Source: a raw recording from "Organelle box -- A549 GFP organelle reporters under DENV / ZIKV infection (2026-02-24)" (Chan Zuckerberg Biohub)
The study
Live A549 human lung adenocarcinoma cells, each well carrying one GFP-tagged organelle marker, were imaged in 3D every 6 hours on a spinning-disk confocal, either uninfected (two wells) or infected with Dengue or Zika virus. The collection allows organelles to be compared across these conditions.

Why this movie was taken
It is one field of an uninfected control, well B3; nobody chose it for what it shows. Left: GFP-tagged VPS35, a marker for retromer / endosomes, as a maximum projection that may not span the cells' whole depth. Right: label-free phase of the same field, one plane. No virus was added here. There are 4 frames, at 0, 6, 12 and 18 h after the first frame; 0.352 µm per pixel. Cells can move, divide or detach unseen between frames. Fluorescence is reduced in size and shown with gamma 0.7 and fixed contrast; the brightest parts can saturate. Bleaching, drift and focus are not corrected. The archive's predicted nucleus and membrane channels are not shown.

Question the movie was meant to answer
Without infection, how do the VPS35 signal and the cells' number, shape and arrangement compare across the four time points, if they change at all?

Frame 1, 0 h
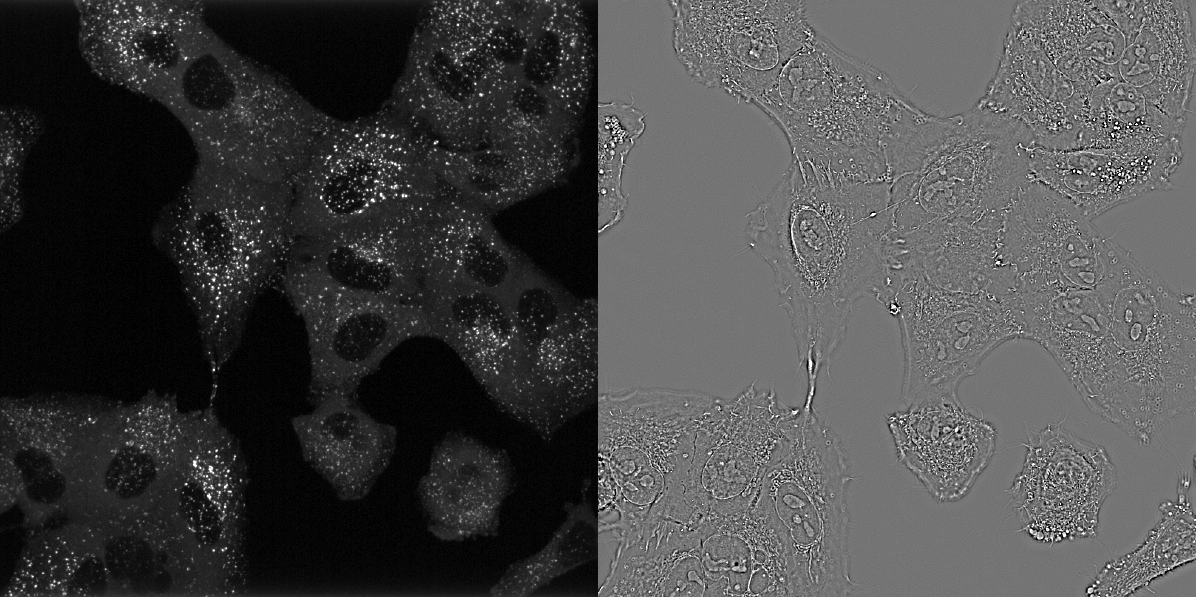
These A549 cells are living epithelial-like lung cancer cells, and their GFP-tagged VPS35 shows where retromer is at work. VPS35 is the scaffold of the VPS26–VPS35–VPS29 complex, which in other work is recruited from the cytosol to endosomes by partners such as Rab7 and SNX3, and there helps rescue receptors and transporters from lysosomal breakdown, returning them to the Golgi or plasma membrane. Both pools are visible here: a diffuse cytosolic haze that leaves the nuclei dark, and many puncta, probably retromer-coated endosomes. Puncta over nuclei most likely lie above or below them, merged by the projection.

Endosome position differs between neighbours. Some cells gather bright puncta beside the nucleus, as expected where dynein carries endosomes toward the centrosome, while others scatter dimmer ones to the periphery; expression level or cell thickness may add to this contrast.

The culture is subconfluent, with spread cells joined in islands around open substrate. A thin process containing puncta runs between two islands, one small cell hangs from its island by a narrow neck, and another stands alone. Nuclei with distinct nucleoli indicate interphase, and I see no obvious mitotic rounding. With no virus added, later frames test how much growth, movement and endosome rearrangement occur anyway.

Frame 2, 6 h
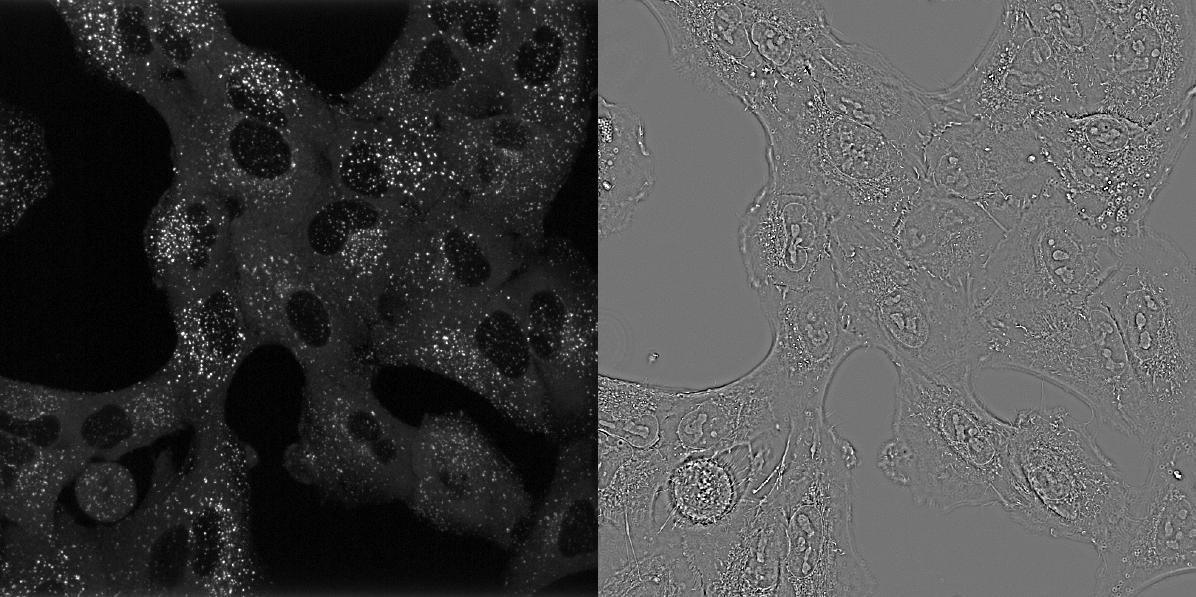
Over six hours the uninfected cells have spread and moved enough to join their islands, and bare substrate falls from about 39% to 27% of the field. Where only a thin process linked two islands, a broad bridge of cells now stands, and the necked cell and its solitary neighbour have apparently flattened and met, leaving rounded openings. At the mouth of one opening, two small ruffled lobes face each other across less than 10 µm of bare substrate. Rac-driven lamellipodia and new cell–cell adhesions probably underlie this.

In the island below that bridge one cell has rounded to about 21 µm across, with VPS35 haze throughout and no dark nucleus. Fine strands reach from it across the space it vacated, like the retraction fibres mitotic cells leave as focal adhesions disassemble (in other work, PMC9106588). This fits mitosis, when nuclear envelope breakdown lets cytosolic protein fill the nuclear space; a rounded dying cell is less likely. Many dim puncta stay scattered through it, so retromer has probably not left endosomes altogether, but no bright cluster remains. A few more nuclei are in view, from division or entry.

Elsewhere VPS35 keeps its haze and puncta, though mean signal over cell area is roughly a tenth lower; spreading, bleaching or which cells are in view could explain that. Retromer endosomes still cluster beside many nuclei, in one cell filling the hollow of a kidney-shaped nucleus, where the centrosome probably lies.

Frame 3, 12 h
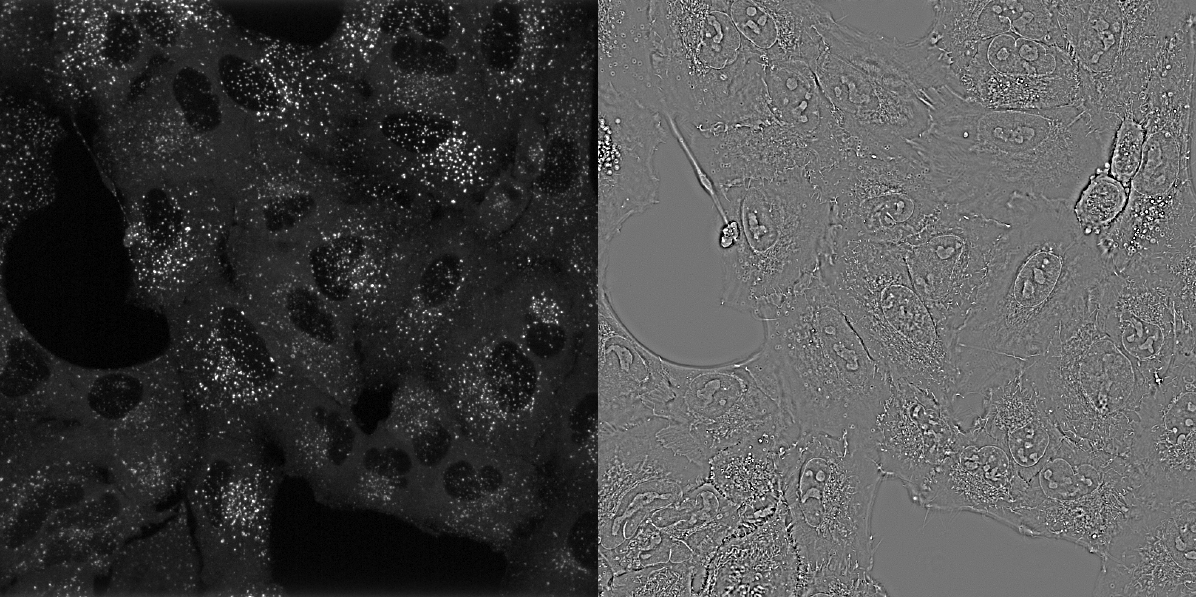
The uninfected cells are closing into a sheet, with bare substrate down to about 12% of the field. The rounded opening between the joined islands is gone, the one beside it has shrunk to a small gap, and the largest bare area is smaller, its upper end now bordered by a cell that has spread in to meet the main group. A thin process carrying VPS35 puncta and ending in a small phase-dense tip lies along that edge, perhaps a retraction tail. Spreading, crawling and division could all contribute.

Proliferation is likely. Where the necked cell and its neighbour met at 6 h, about four compact nuclei now sit in cells with the same fine, dim puncta, as expected if both divided, though they were not followed. The rounded cell is gone and several nuclei crowd its area, which fits completed mitosis, though six hours is too long to trace its descendants. Beside the granule-rich cells at the sheet's far side, two compact, adjoining cells have bright rims in phase. They could be recent daughters still flattening, or neighbours losing their hold on the substrate.

VPS35 remains cytosolic and punctate, at much the same level as at 6 h. Retromer endosomes still fill the hollow of what is probably the same kidney-shaped nucleus, so endosome positioning persists while the cells rearrange.

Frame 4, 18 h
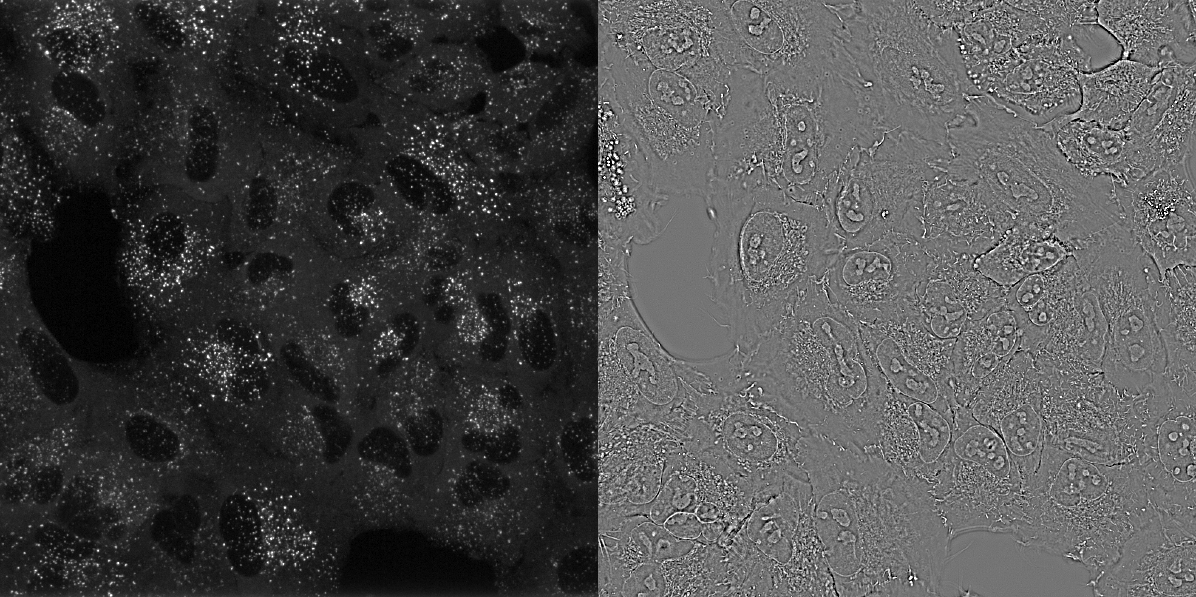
The uninfected cells keep filling the remaining substrate, which is now about 6% of the field. The small gap between the joined islands has closed, the opening along the top edge is gone, and the two largest openings have shrunk as cells extend over their margins. The thin process beside the largest opening is no longer visible, as expected if it was a retraction tail. Closure is not one-way: among bright-rimmed cells near the compact pair of 12 h, a new gap of about 150 µm² and smaller ones beside it lie where cells stood before, probably through local contraction or detachment.

Small, closely spaced nuclei now crowd the middle of the sheet. Division and inward migration could both contribute, but I see no clear mitotic figure. The compact pair cannot be picked out again: several cells in its neighbourhood are still compact and bright-rimmed, now with distinct nucleoli. This leaves recent division and weakening attachment both possible.

VPS35 stays cytosolic and punctate, with mean signal over cell area unchanged since 12 h. Retromer endosomes gather tightly in the hollows of several curved nuclei, probably around centrosomes, while other cells keep dim, scattered puncta. Growth and rearrangement over 18 h therefore occur without virus, and differences between neighbouring cells look larger than any change over time.

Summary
VPS35 is the retromer scaffold. In other work, it exchanges between cytosol and endosomes, where retromer helps return receptors and transporters to the Golgi or cell surface. Both pools are visible throughout: a cytosolic haze that leaves interphase nuclei dark, and many puncta that are probably retromer-coated endosomes. Some cells gather these beside the nucleus, probably around the centrosome, while others scatter them.

At 0 h the A549 cells form separated islands with broad bare substrate. By 6 h spreading cells have bridged islands, and one rounded cell with retraction fibres is probably in mitosis. By 12 h most gaps have shrunk or closed, the rounded cell is gone, and about four compact nuclei lie where two small cells had met. By 18 h the sheet is nearly continuous, with small crowded nuclei in its middle. Division, spreading and migration probably all contribute. Small new gaps among bright-rimmed cells, absent at 12 h, show that contacts can also open.

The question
The movie answers this partly. All four frames show cytosolic and punctate VPS35. Mean signal over cell area falls about 14% from 0 to 6 h, then holds steady; another field of this well falls about 19% by 18 h, while one in the second uninfected well stays nearly flat, so bleaching, cell spreading or sampling could explain it. Detected puncta per cell area fall about 18% over 18 h. Juxtanuclear clusters are present from 0 h. Puncta are somewhat more unevenly spread after 0 h, but no more so at 18 h than at 6 h, so the movie gives no good evidence that crowding gathers them. Nuclei in view rise from a little over twenty at 0 h to about forty at 18 h (counted by eye), and bare substrate falls from about 39% to 27%, 12% and 6%. Cells change from loose islands to a packed sheet. One field, six-hour gaps and uncorrected bleaching or focus cannot separate division from entry or exclude small intensity changes.

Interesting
1. Retromer endosomes fill the hollows of curved nuclei, clearly at 6, 12 and 18 h. In other work, sorting nexins link retromer to the dynein activator dynactin (PMC2714578), which could gather endosomes at the centrosome. A density effect looked possible by eye, but unevenness of puncta did not follow crowding: it rose as one sister field filled and did not in another. Position beside nuclei: confident; density effect: unsupported. Test: centrosome labelling, controlled seeding densities, 3D measurement and dynein inhibition.

2. The rounded cell at 6 h keeps many dim puncta, scattered through a bright haze, and lacks the brightest ones seen in neighbours. Retromer probably stays on at least some endosomes in mitosis while juxtanuclear clusters disperse; partial release to the cytosol, or the cell's thickness in projection, could also contribute. Low confidence, from one cell. Test: minute-scale 3D imaging with DNA and endosome markers.

3. Some cells hold abundant coarse phase granules, seen at both flanks of the field from 0 to 18 h, without equally prominent VPS35. These could be lipid droplets, lysosomes or lamellar bodies. In other work, A549 held for 11 days in differentiation medium had lipid droplets, and multilamellar bodies only at 21 days (PMC5085087), so droplets or lysosomes are likelier in growing cells. The difference between cells is fairly clear; granule identity is not. Test: neutral-lipid, LAMP1 and ABCA3 labelling, with electron microscopy.

